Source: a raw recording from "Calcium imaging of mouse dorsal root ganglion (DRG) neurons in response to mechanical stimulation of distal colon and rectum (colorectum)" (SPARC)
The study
The authors apply mechanical stimuli (distension, fluid shear of the lining) and then chemical stimuli to the mouse distal colon and rectum (colorectum), and image the attached DRGs from T12 to S1 to map where colorectal sensory neurons lie and what they respond to.

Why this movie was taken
It is one of many recordings made to survey single-neuron activity, not chosen for what it shows. It films a live ex vivo L2 ganglion of mouse 20200924 (saline group), still connected to the colorectum. VGLUT2 sensory neurons express the calcium sensor GCaMP6f (brighter when calcium rises). The file name indicates graded distension, in steps from 15 to 60 mmHg; step times are not recorded. Only a small share of a ganglion's neurons serve the colon. Left: widefield fluorescence, reduced in size. Right: the same field, aligned, showing each spot's rise over baseline relative to its surroundings (black none, white 5%), lightly smoothed in space and time. It hides field-wide changes; focus shifts, movement or debris can light it up, and rings or crescents during shifts are probably dust. The 175 frames are one in 7 of 1225, so brief events can be missed. No time stamps (complete recordings of the series last about 30 to 35 s) and no scale.

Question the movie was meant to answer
Do any neurons in this ganglion change their calcium signal during colorectal distension, and if so which, where and when?

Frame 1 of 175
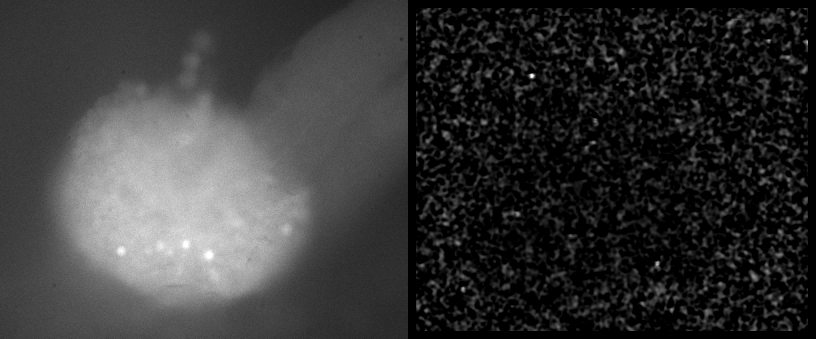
This L2 ganglion is a packed ball of sensory neuron cell bodies, with a paler trunk beside it that is probably its nerve or root. Each neuron is pseudounipolar: one branch of its axon runs to a peripheral target and the other to the spinal cord. Colonic afferents at this level are known to travel mainly in the lumbar splanchnic nerve. When the gut wall stretches, mechanically gated channels depolarize their endings, and spikes that invade the soma open voltage-gated calcium channels. GCaMP6f in the VGLUT2 neurons reports that calcium entry, so the soma stands in for endings out in the colon. Graded distension asks which few cells serve the colon and at what pressure they are recruited; most neighbours supply skin, muscle or other organs and should stay silent.

For now the ganglion appears to be at rest. Most somata merge into a diffuse glow, while a handful near the margin opposite the trunk stand out as bright, round cells. Their brightness alone does not show firing: they may express more sensor, lie nearer the focal plane, or hold high calcium because of injury. The change map shows only scattered grain and a few specks, with no convincing soma-sized rise, including at those bright cells.

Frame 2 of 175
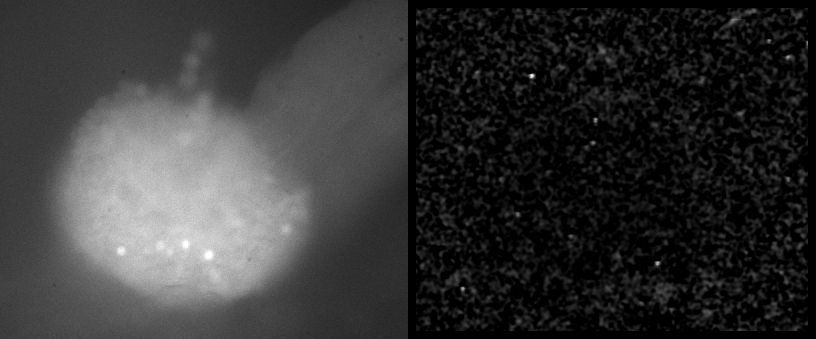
The ganglion still looks quiet: no soma shows a convincing calcium rise, and the bright cells near the margin keep about the same brightness, with no matching spot on the change map. Steady brightness fits high resting fluorescence better than a fresh burst of spikes, which in other GCaMP6f recordings gives a quick rise and a slower decay.

The tissue does not move measurably either. The change map only looks clearer because its grain is finer than in the first frame. The sharp points that now stand out sit beside small dark specks, some of them outside the ganglion, and are as strong as before, so they are probably dust seen against a ganglion that starts out slightly away from its average position. Nothing suggests that the colon is being stretched yet, so the silence may simply precede distension.

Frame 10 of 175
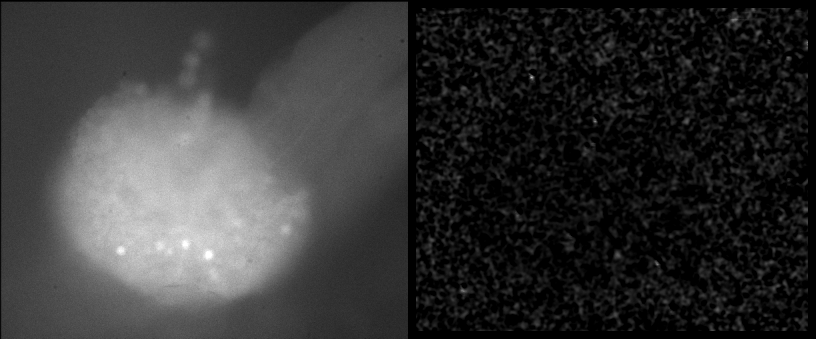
The sensory neurons remain quiet over this interval, roughly a second and a half if the recording has the usual length. The bright marginal somata hold their GCaMP6f brightness and none lights up on the change map, so no distension-evoked calcium entry is detectable. Either the colon is not yet being stretched enough to recruit this ganglion's colonic afferents, or those neurons lie too deep or fire too few spikes for widefield imaging to resolve.

The ganglion holds its place through frame 9 and then shifts abruptly by a small amount at frame 10. The sharp points fade together over the same stretch, inside and outside the ganglion, which supports dust against tissue rather than firing. In several other distension recordings of this series, including one from another mouse, the ganglion jumps at almost the same moment. That timing points to the first programmed pressure step, probably 15 mmHg, tugging the ganglion through its nerve. If so, its onset recruits no visible neuron.

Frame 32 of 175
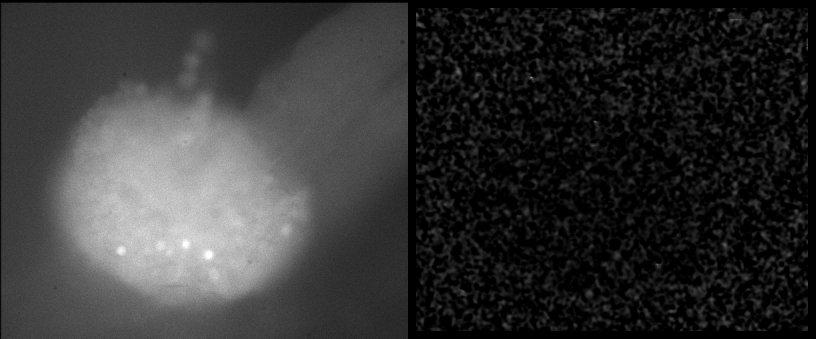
One dim neuron gives a brief calcium signal during what is probably the first distension step. It lies just to the trunk-facing side of the brightest marginal soma. A soma-sized patch appears there at frame 22, peaks at 23 and is fading by 24, a rise of only about 1.5% lasting roughly 0.6 s if the recording has the usual length. In the earlier ganglion preparation from this kind of study, GCaMP6f resolved single action potentials (PMC6513768), so one or a few spikes could be enough.

The ganglion keeps the small displacement that began at frame 10 right through this stretch, and the neighbouring dust point does not brighten with the patch, so movement explains it poorly. It comes more than two seconds after the probable step onset, so a response to the pressure change itself is unlikely; a late, sparse response or spontaneous firing would both fit.

A faint, diffuse glow over the bright neuron beside the trunk between about frames 22 and 28 stays too near the noise to count. The brightest marginal soma shows only a dim patch that waxes and wanes close to the noise.

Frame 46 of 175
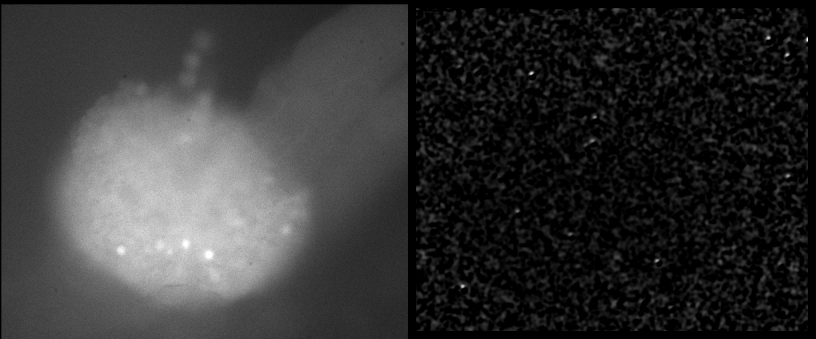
The ganglion slips back at frames 33 and 34 and is pulled out again, further than before, at 40 and 41. This fits the end of the first pressure step and the start of the second, probably 30 mmHg, because other recordings of the series shift at nearly the same times. Dust points light up over ganglion, trunk and bare background as the tissue moves.

The dim neuron beside the brightest marginal soma fires again. It gives a weak signal at 36 and 37, while the ganglion rests between steps, then a stronger one that appears at 40, holds at 41 and is gone by 44, a rise of about 2.5%. The decay comes while the ganglion stays displaced and the nearby dust point stays lit, so this is probably calcium entry rather than movement. The stronger rise coincides with the new pull and could be a brief response to the onset of stretch, but the weaker one precedes it.

A faint, diffuse patch over the bright neuron beside the trunk, between about 32 and 37, is a place to watch.

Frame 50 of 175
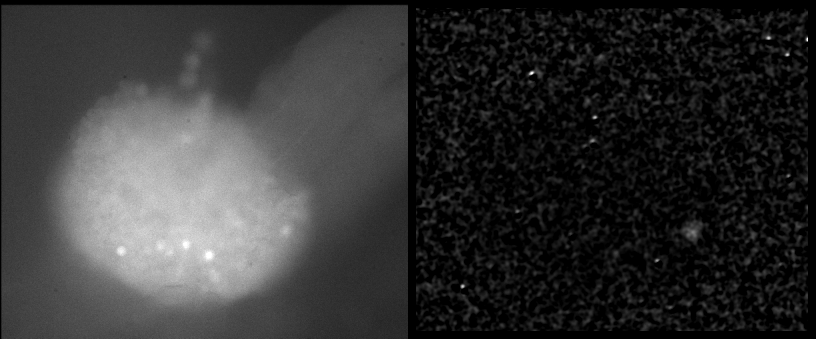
A second sensory neuron now shows probable calcium entry: the bright soma at the margin beside the trunk. A patch is just detectable over it at frame 47, then strengthens through frame 50, roughly 0.7 s if the recording has the usual length. The rise is only about 2%, too small to see in the raw view.

Movement explains this poorly. The ganglion holds a steady displaced position, the other bright somata show no matching rise, and the dust points hold or fade while this patch grows. A progressive build-up fits a train of spikes reaching the soma, each adding calcium faster than it is cleared. The patch is diffuse and wider than the bright cell, so light may be scattered from it or from a deeper neighbour.

The rise begins more than a second after the probable start of the second pressure step. The neuron may be a colonic afferent recruited late in that stretch, but spontaneous firing or a local focus change remains possible. The dim neuron beside the brightest marginal soma is quiet.

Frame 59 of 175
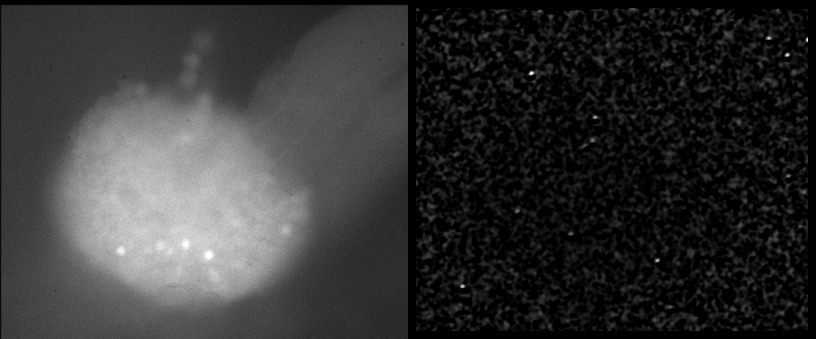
The neuron at the margin beside the trunk has stopped firing, or nearly so, and is clearing its calcium. Its patch holds near its peak through frame 51, is barely detectable at 53 and is lost in the grain by 55, a decay of under a second if the recording has the usual length. Pumps and exchangers probably removed the calcium once spikes stopped arriving, a speed plausible for GCaMP6f after a short burst.

The ganglion stays displaced and the dust points persist while the patch vanishes, which strengthens the case for calcium over movement, though a brief local focus change or a deeper neighbour remains possible. If the displacement marks the second pressure step, the cell stopped while the stretch was still held. Splanchnic mesenteric afferents often adapt rapidly to distension (PMC6288476), but the delay after onset fits that poorly, and spontaneous firing would look the same.

No other soma joins in, and the dim neuron beside the brightest marginal soma is silent, so most of this probable step passes without visible recruitment.

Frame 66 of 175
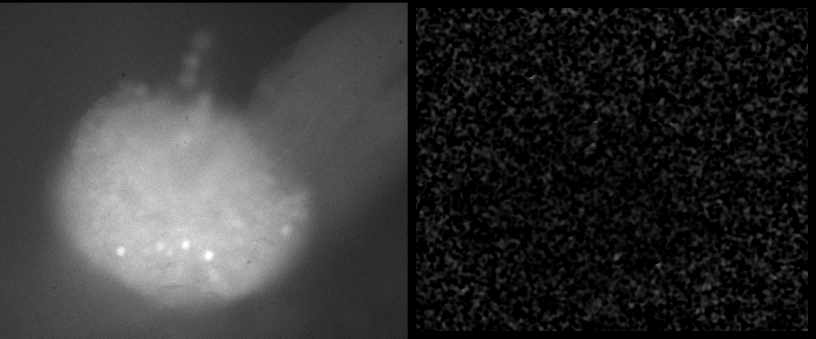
The pull on the ganglion ends, and its sensory neurons stay quiet as it does. The tissue springs most of the way back between frames 64 and 65, within about 0.2 to 0.4 s, and the dust points vanish with it. The displacement had been held for about 24 frames. In the earlier study with this kind of preparation each pressure step lasted 5 s (PMC6513768), which would make a frame about 0.2 s, close to the usual length of these recordings. Together with the matching timing in other recordings, this makes the end of the second pressure step the likeliest cause. A gut contraction is less likely, since that earlier study bathed the gut in nifedipine, which relaxes smooth muscle.

The neuron beside the trunk does not fire detectably again, and no other soma shows a rise as the stretch is released. Its earlier signal ended well before this return, so recovery of position cannot explain that decay.

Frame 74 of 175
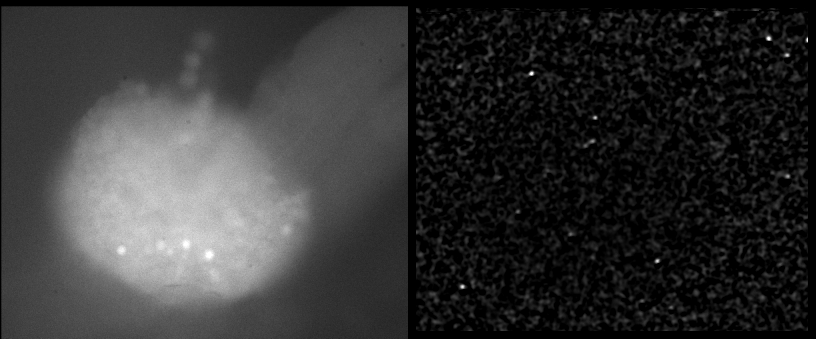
The sensory neurons remain silent while the ganglion is displaced again, probably by the third pressure step, 45 mmHg if the usual order was followed. After a still start, the tissue jumps within two frames at 73 and 74, further than at the previous step, and the dust points sharpen over ganglion, trunk and bare background together. The three displacements have come at regular intervals of about 31 to 33 frames and each is larger than the last, as a programmed series of rising pressures would produce; irregular contraction or bath flow would fit less well.

Neither the neuron beside the trunk nor the dim neuron beside the brightest marginal soma shows a patch as this shift begins. An abrupt displacement alone therefore does not light up either cell, which strengthens the case that their earlier rises were calcium. It also argues against a reliable response to the onset of stretch.

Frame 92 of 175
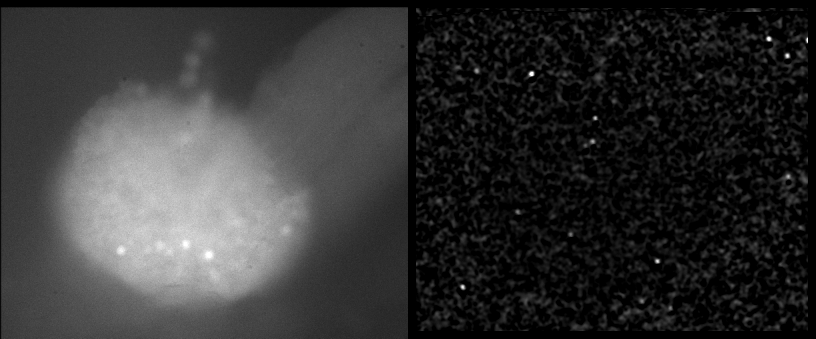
The dim neuron beside the brightest marginal soma fires briefly in the middle of the third displacement, which is probably the third pressure step. A soma-sized patch appears at frame 89, peaks at 90 and is gone by 92, about 0.6 s if the recording has the usual length. It sits where this neuron's earlier signals appeared, which makes a real cell with intermittent firing likely. The rise is only about 1.4%, so a few spikes could account for it.

The ganglion holds its new position steadily throughout, and the neighbouring dust point stays constant while the patch comes and goes, so movement is a poor explanation. The burst comes more than three seconds after the pull began, so again it does not mark the onset of stretch.

The neuron beside the trunk shows no response at this larger displacement. If its earlier rise had been a graded response to distension, a stronger stretch should have recruited it again, so chance or spontaneous firing gains some ground for that cell.

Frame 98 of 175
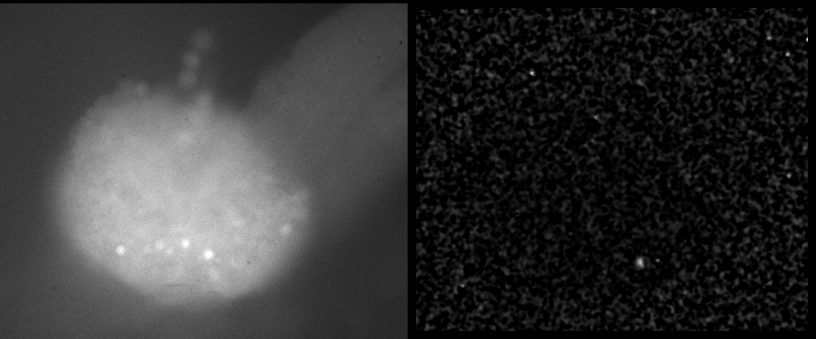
The dim neuron beside the brightest marginal soma now gives its strongest signal so far. Almost nothing stands above the grain there at frame 96. A soma-sized patch appears at 97 and is brighter and more compact at 98, a rise within about 0.4 s if the recording has the usual length. No distinct bright soma marks the spot in the raw view, so the neuron probably has low resting fluorescence or lies deeper.

Meanwhile the ganglion slips back between 97 and 98, probably as the third pressure step ends, and the dust points fade, including the one beside this cell. The opposite direction of change favours spike-driven calcium entry over dust. The rise is already present at 97, while the tissue is still fully displaced, so the cell may have begun firing just before the return or within the same frame. That leaves a response to falling pressure possible, but the cell gave nothing at the previous release, and coincidence is as likely.

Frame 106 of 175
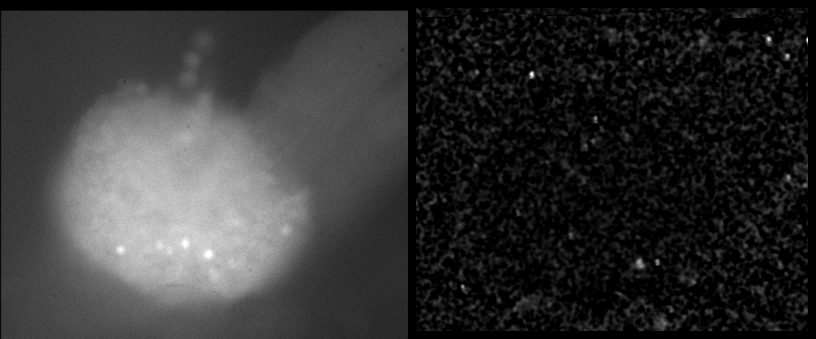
The dim neuron beside the brightest marginal soma keeps firing through the rest between two pressure steps. Its calcium signal climbs to a peak of about 5% at frames 101 and 102, drops at 103 and reaches a low point at 104 without quite clearing. That event lasts roughly 1.5 s if the recording has the usual length. The dust points are almost absent at the peak, so movement explains the signal poorly. Continued spiking probably sustained calcium entry for about a second, after which pumps and exchangers outpaced it.

At 106 the ganglion is pulled out of place again, further than at any earlier step, which fits the onset of the fourth and highest pressure, probably 60 mmHg. Dust points return together and diffuse patches appear along and beyond the margin opposite the trunk. In the same frame the neuron brightens by several percent while the brightest soma next to it dims slightly, so new firing is more likely than movement. A response to the onset of strong stretch is possible, but the cell was already active before the pull began. No other soma responds convincingly.

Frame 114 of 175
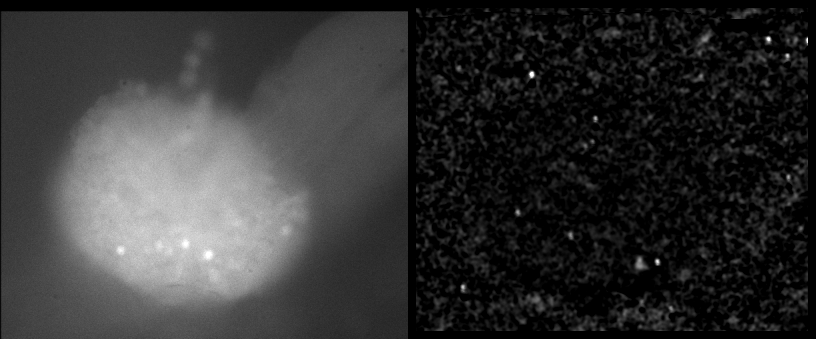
The dim neuron beside the brightest marginal soma fires repeatedly during the largest displacement, probably the fourth pressure step. Its calcium signal peaks at frame 106, again around 109 and 110, and again at 113 and 114, with dips near 108 and 111 to 112. The peaks are 3 to 4% above rest and come a little under a second apart if the recording has the usual length, though sparse sampling cannot establish a rhythm. Each may be a single spike or a short burst topping up calcium before it is cleared.

The ganglion's position barely changes after 106 and the dust points hold, while this patch rises and falls, so movement cannot produce the fluctuation. Diffuse bands along the margin opposite the trunk and a slight dimming of the brightest soma suggest a small tilt or focus change, which could add a steady offset but not the peaks.

Sustained firing under the highest pressure would suit a high-threshold colonic afferent. The cell was already active in the rest before this step, however, so the pressure may be modulating ongoing firing rather than starting it. The neuron beside the trunk stays silent.

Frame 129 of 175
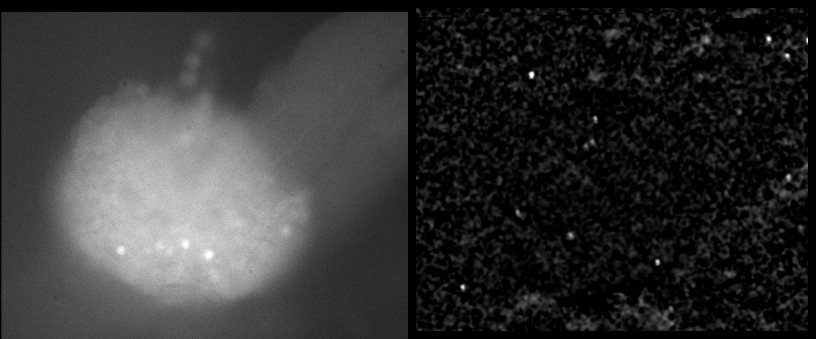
The dim neuron beside the brightest marginal soma fires in repeated short events and then stops while the stretch is probably still held. Its calcium signal is strong at frame 114, near baseline at 116, clear again at 119, lower at 121, strong at 123 and lost in the grain by 127 to 129. The rises lie a little under a second apart if the recording has the usual length, though the sparse sampling cannot establish a rhythm. GCaMP6f in a preparation like this resolved single action potentials up to about 4 Hz (PMC6513768), so each rise may be one spike or a few.

The dust points and the diffuse bands along the margin opposite the trunk stay lit, so the ganglion remains displaced while this patch alone comes and goes. That rules against a steady tilt or focus change. The peaks at 119 and 123 are about as large as those before, so there is no gradual decline of the kind expected from slow adaptation; the firing simply ceases about a second before this interval ends.

A broader, fainter patch on the neuron's trunk-facing side stays too near the noise to count as another responder. The neuron beside the trunk remains silent.

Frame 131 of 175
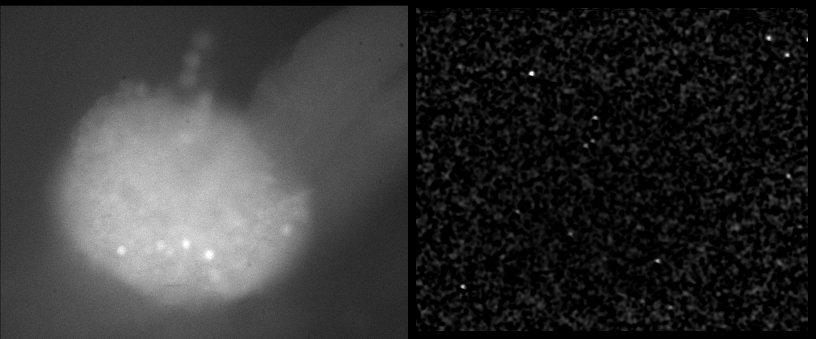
The ganglion begins to spring back from its largest displacement, probably as the fourth pressure step ends, and its sensory neurons show no calcium rise as it does so. The displacement had been held for about 24 frames, as long as the earlier ones. It eases slightly at frame 130 and falls by about half at 131, while the diffuse bands along the margin opposite the trunk sink into the grain and the dust points shrink but remain. The bands' earlier loss suggests that a tilt or focus change recovers before the sideways shift is complete.

The dim neuron beside the brightest marginal soma stays silent, with only the neighbouring dust point lit there. At the previous return it was already brightening by this point, so the release of stretch does not reliably make it fire.

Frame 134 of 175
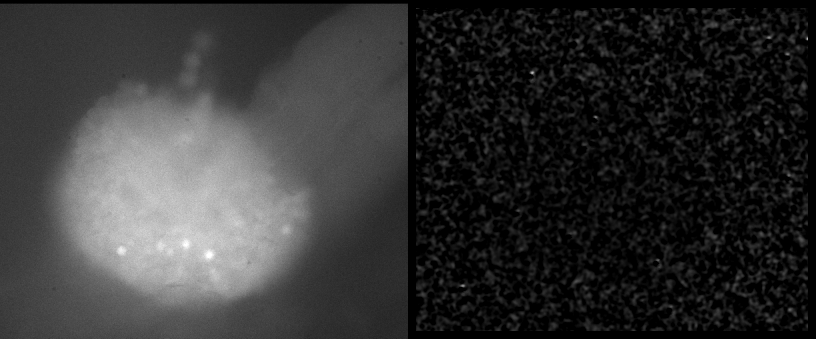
The ganglion settles most of the way back, and its sensory neurons stay silent. The tissue completes its quick return by about frame 132 and then hardly moves, resting a little away from where it began. The dust points shrink through 132 and 133, and by 134 only faint flecks are left, one beside the dim neuron. A fast recoil followed by a small residual offset is what one would expect if distending pressure had been dropped while the gut or its nerve kept some slack.

The dim neuron, beside the brightest marginal soma, shows no calcium rise. At the previous return its signal was near its peak four or five frames later; a comparable time has now passed, so a consistent response to release looks unlikely. It was already silent before this release, so adaptation or a pause in ongoing firing would each explain the quiet. The neuron beside the trunk is also silent.

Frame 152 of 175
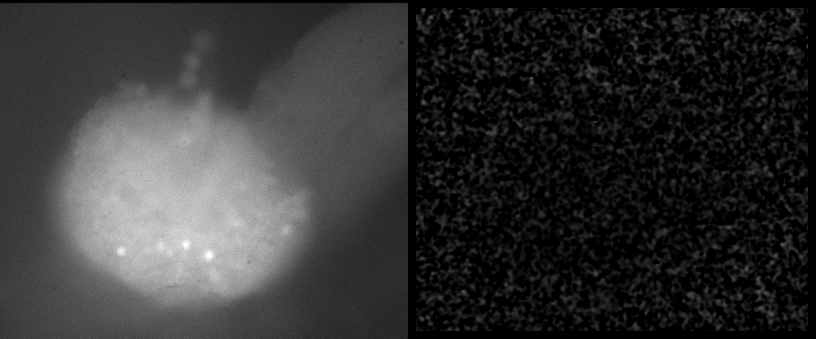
The dim neuron beside the brightest marginal soma fires again after a long quiet spell, with the ganglion at rest. Its site stays in the grain from frame 134 to 148. Then a compact patch appears at 150, is weaker at 151 and is gone by 152, a rise of about 2% lasting roughly half a second if the recording has the usual length. The ganglion only creeps slowly toward its starting position over this stretch and the neighbouring dust point stays faint, so movement is a poor explanation. No new pull is visible, and the last one ended about 19 frames, or four seconds, earlier. The cell can therefore fire without a detectable pressure step, which makes ongoing or spontaneous firing more likely, or a delayed after-effect of strong stretch.

A small, flattened spot also appears near the margin opposite the trunk at about 140, peaks at 141 near 2 to 3% and fades by 145, with a faint return around 150. The quick rise and slower fall could be a third neuron. However, it lies along a fine dark curved edge with no distinct soma beneath it, so a local shift of that edge is at least as likely. The neuron beside the trunk remains silent.

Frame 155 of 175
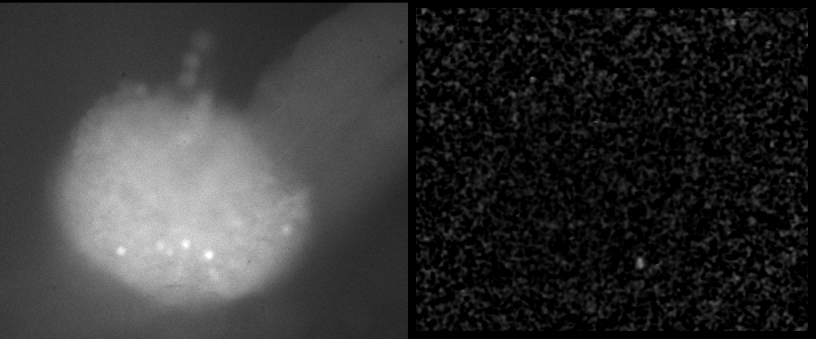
The dim neuron, just to the trunk-facing side of the brightest marginal soma, fires again less than a second after its last brief signal. Its site is in the grain at frames 152 and 153, then a compact, slightly elongated patch appears at 154 and is a little brighter at 155. That is a rise within about 0.2 to 0.4 s if the recording has the usual length, fast enough for a spike or a short train opening calcium channels in the soma.

The ganglion is near its resting position, and the neighbouring dust point stays faint as the patch grows, so movement is a poor explanation, though a very local focus change is possible.

Two small signals about a second apart, in the absence of any new pull, resemble the spacing of its peaks during the largest displacement. The neuron therefore needs neither displacement nor release to fire. Spontaneous activity looks more likely, perhaps raised after the strong stretches. The neuron beside the trunk stays silent.

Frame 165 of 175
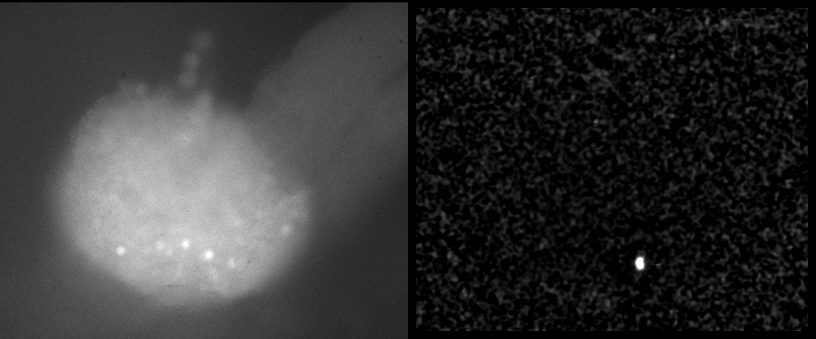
The dim neuron, beside the brightest marginal soma, is now loading calcium more strongly than at any time so far. The signal seen at frame 155 had cleared by 157. A new rise appears at 158 and 159, holds at a moderate level to 161, then grows through 163 and reaches the map's 5% ceiling at 164 and 165. In the raw view the soma brightens by about 10% at 165. The climb takes about a second and a half if the recording has the usual length, as expected if spikes arrive faster than pumps can clear their calcium.

For the first time the soma itself stands out in the raw view, as a compact spot. It therefore probably lies near the focal plane and was dim because of low resting calcium or little sensor, rather than depth as I had suggested.

The ganglion does not move and the dust points stay faint, so movement is a poor explanation. No new pressure step is evident either: each earlier one pulled the ganglion, and the last pull ended about seven seconds ago. An intensifying spontaneous burst, or delayed hyperexcitability after strong stretch, fits better than a fresh distension. No other soma joins in.

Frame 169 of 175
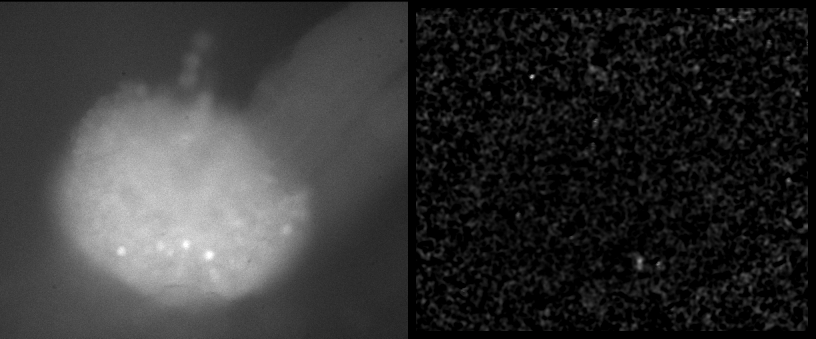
The dim neuron, beside the brightest marginal soma, has probably stopped its strong burst and is clearing the calcium. Its core stays at the map's ceiling through frame 167 while the patch shrinks, fades at 168 and is only faint by 169. In the raw view the rise has halved by 167, about 0.4 s after the peak if the recording has the usual length. The soma also sinks back into the ganglion's glow while the other bright somata hold steady, so a general focus change does not explain the loss. Pumps and exchangers probably outpaced entry once spikes became sparse.

The strong part of the event lasted under two seconds, without any pull on the ganglion before or after it. That fits a self-limited burst better than a response to maintained stretch.

A few dust points sharpen slightly at 168 and 169 as the tissue creeps slowly back toward where it began, but the change is far smaller than at a pressure step, and the decay was already under way. No other neuron responds.

